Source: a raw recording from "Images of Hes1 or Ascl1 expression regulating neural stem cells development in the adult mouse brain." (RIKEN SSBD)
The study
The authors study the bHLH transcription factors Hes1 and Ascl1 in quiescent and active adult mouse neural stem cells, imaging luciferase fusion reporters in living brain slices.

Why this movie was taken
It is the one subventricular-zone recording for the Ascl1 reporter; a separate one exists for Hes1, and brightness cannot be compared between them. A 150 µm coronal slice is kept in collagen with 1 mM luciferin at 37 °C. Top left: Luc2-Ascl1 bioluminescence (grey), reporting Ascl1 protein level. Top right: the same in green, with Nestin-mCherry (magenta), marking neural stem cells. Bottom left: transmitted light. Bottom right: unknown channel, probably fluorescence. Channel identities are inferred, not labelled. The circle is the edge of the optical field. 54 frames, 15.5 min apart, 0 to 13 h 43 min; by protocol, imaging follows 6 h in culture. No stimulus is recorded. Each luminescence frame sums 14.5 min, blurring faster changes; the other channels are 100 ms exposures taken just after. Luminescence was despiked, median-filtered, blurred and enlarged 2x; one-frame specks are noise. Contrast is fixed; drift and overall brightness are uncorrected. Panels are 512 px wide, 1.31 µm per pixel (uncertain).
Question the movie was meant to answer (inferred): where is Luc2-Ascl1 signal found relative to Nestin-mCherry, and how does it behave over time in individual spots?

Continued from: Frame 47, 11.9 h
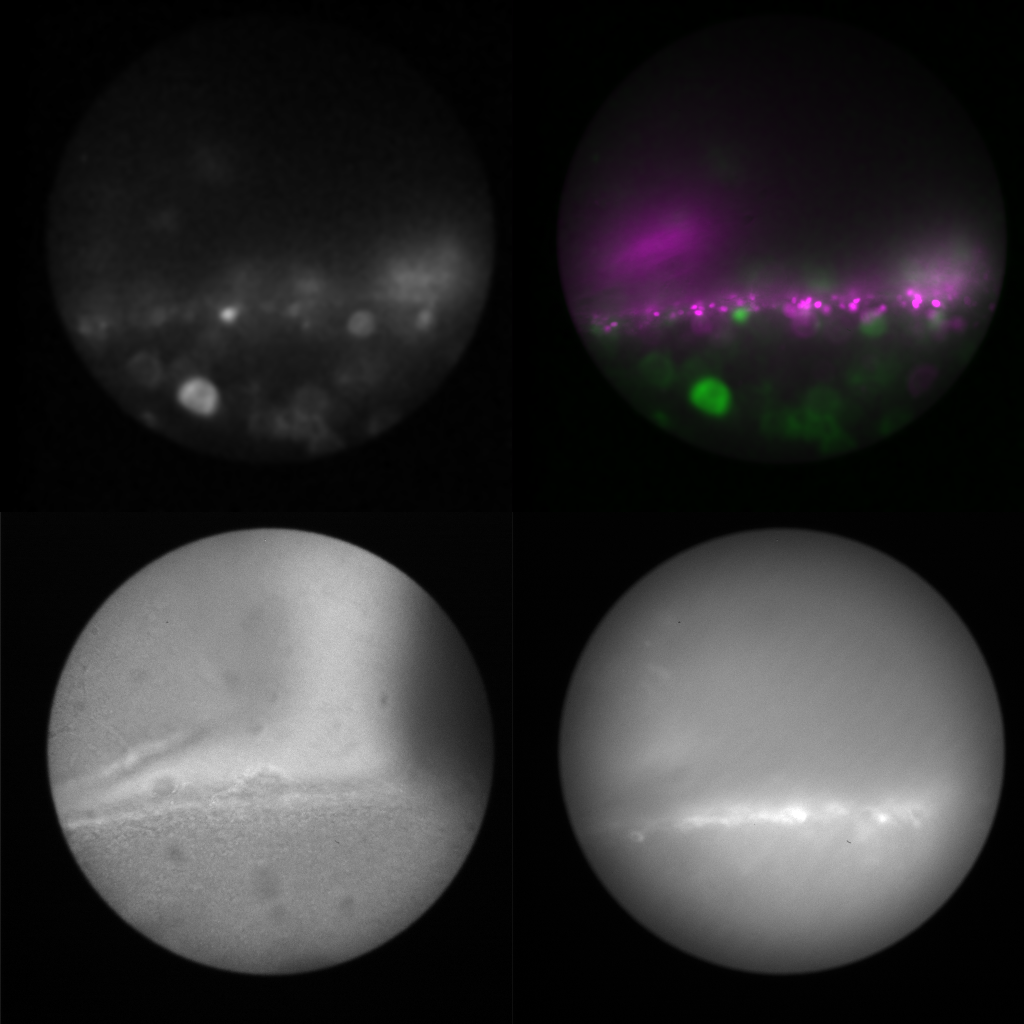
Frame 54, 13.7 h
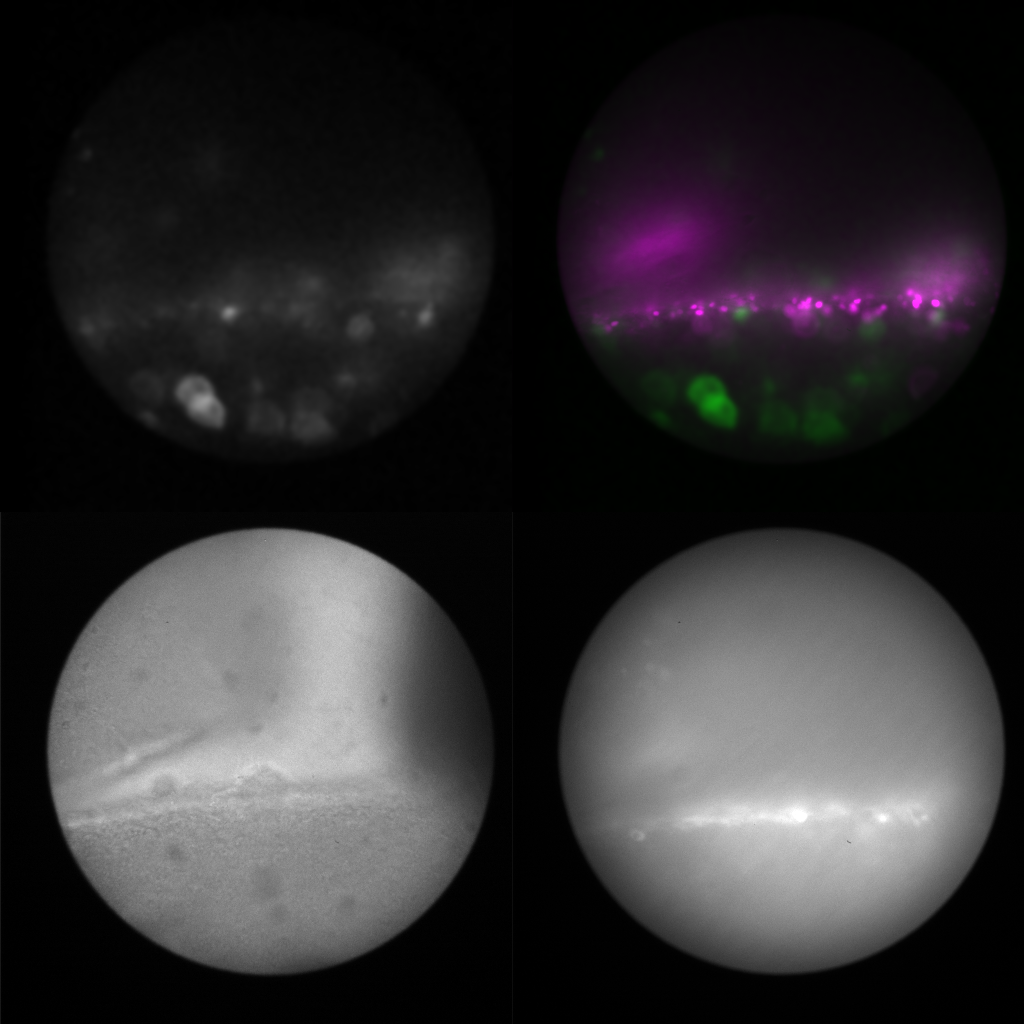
The brightest parenchymal Ascl1 source now resolves into at least two, and both stay bright. The disc elongates from about 12.4 h and shows two overlapping discs by 12.9 h, with centres about 30 µm apart by the end along a line slanting away from the wall. Their combined light stays nearly constant as they part, so no large change in Ascl1 accompanies the separation. An Ascl1-positive progenitor may have divided, but two cells already overlapping could simply have moved apart; without visible mitosis, both remain possible. The disc's sustained brightness may therefore have summed two cells. Neither shows matching Nestin-mCherry, which would suit progenitors beyond the stem-cell stage, though defocus could hide weak signal.

The deeper patch likewise separates into distinct discs. On the wall, the compact source loses about a third of its light, while one near the opposite end sharpens and brightens slightly as the surrounding haze fades; Ascl1 or focus may have changed there. The source beneath the row that pulsed earlier declines without recovering, so its Ascl1 cycling may have stopped, or its light may simply be limited by failing luciferin, oxygen or cell health. The Nestin row stays fixed.

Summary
Nestin-mCherry marks a stem-cell row along the ventricular wall, which stays in place for 13.7 h while Luc2-Ascl1 output changes around it. In other work, Ascl1 is low in quiescent stem cells and SVZ B cells and rises in intermediate progenitors (PMC3069117, PMC6805120). Here Ascl1 starts high in two wall clusters and in parenchymal sources seen largely as defocused discs. The wall clusters dim during the first 3 h. One source just beneath the row pulses repeatedly in place, peaking at about 0.8, 3.1, 5.2 and 10.7 h. From about 1 to 6.5 h, other sources shift by 15–35 µm, mostly away from the wall, while tissue landmarks hold nearly still, so some Ascl1-positive cells are probably migrating. Near 8 h, output diverges: some sources fade in place while the far-end disc brightens. By 11.9 h most signal is weak, but one compact wall source and the far-end group persist. That group resolves into two discs by 12.9 h. General dimming probably mixes falling Ascl1 with declining luciferin, oxygen or cell health.

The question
The movie answers location partly and dynamics in a few sources. Ascl1 lies on or just beneath the Nestin row and in the parenchyma, whereas long Nestin-positive stretches carry little (0.0 and 2.8 h), although weak Ascl1 points lie along them. Most parenchymal discs lack matching Nestin, but blur and glare prevent cell-by-cell assignment. Over time, spots behave differently: some fade, some move, and the compact wall source remains visible throughout. The source beneath the row near the large cluster does cycle: its first three peaks are 2.1–2.3 h apart, it dips by about 40% at 2.1 h and a quarter at 4.0 h, and after a long fall to about 9 h it peaks again near 10.7 h. Its width stays near 30 µm, and overall light and Nestin focus show no matching change, so focus and luciferin supply explain this poorly. The spacing fits the 2–3 h Ascl1 oscillation of cultured neural stem cells (PMC4523821). It is one source, possibly more than one cell, and the first peak is briefly saturated and overlaps early settling. Moving or overlapping sources cannot be judged this way, so how common oscillation is stays open.

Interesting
1. The far-end Ascl1 group outlasts its neighbours and ends as two discs, while the source near the large cluster pulses. Sustained and oscillating Ascl1 may thus coexist in one slice, but the far-end light sums at least two cells. Overlapping discs already present at 6.5 h make pre-existing neighbours at least as likely as division. Confidence in persistence is high and in division low. Sparse nuclear labelling with z-stacks, then EdU, would test this.

2. A weak Nestin-mCherry disc sits in the parenchyma beneath the larger wall cluster from the start, nearly fixed, without comparable Ascl1. It could be a displaced stem cell, a vessel-associated Nestin-positive cell or out-of-focus signal. Confidence in its presence is high and in its identity low. GFAP, Sox2 and CD31 or PDGFRβ staining with confocal depth would distinguish these.

3. On the ventricular surface in transmitted light, one rounded bulge is present from the start, while a second near the middle of the wall grows through to 13.7 h. Ependymal swelling or cell extrusion could indicate culture stress and contribute to signal loss. Confidence in the growth is moderate and in the cause low. A viability dye, cleaved-caspase-3 staining and a constitutive luciferase slice would help.

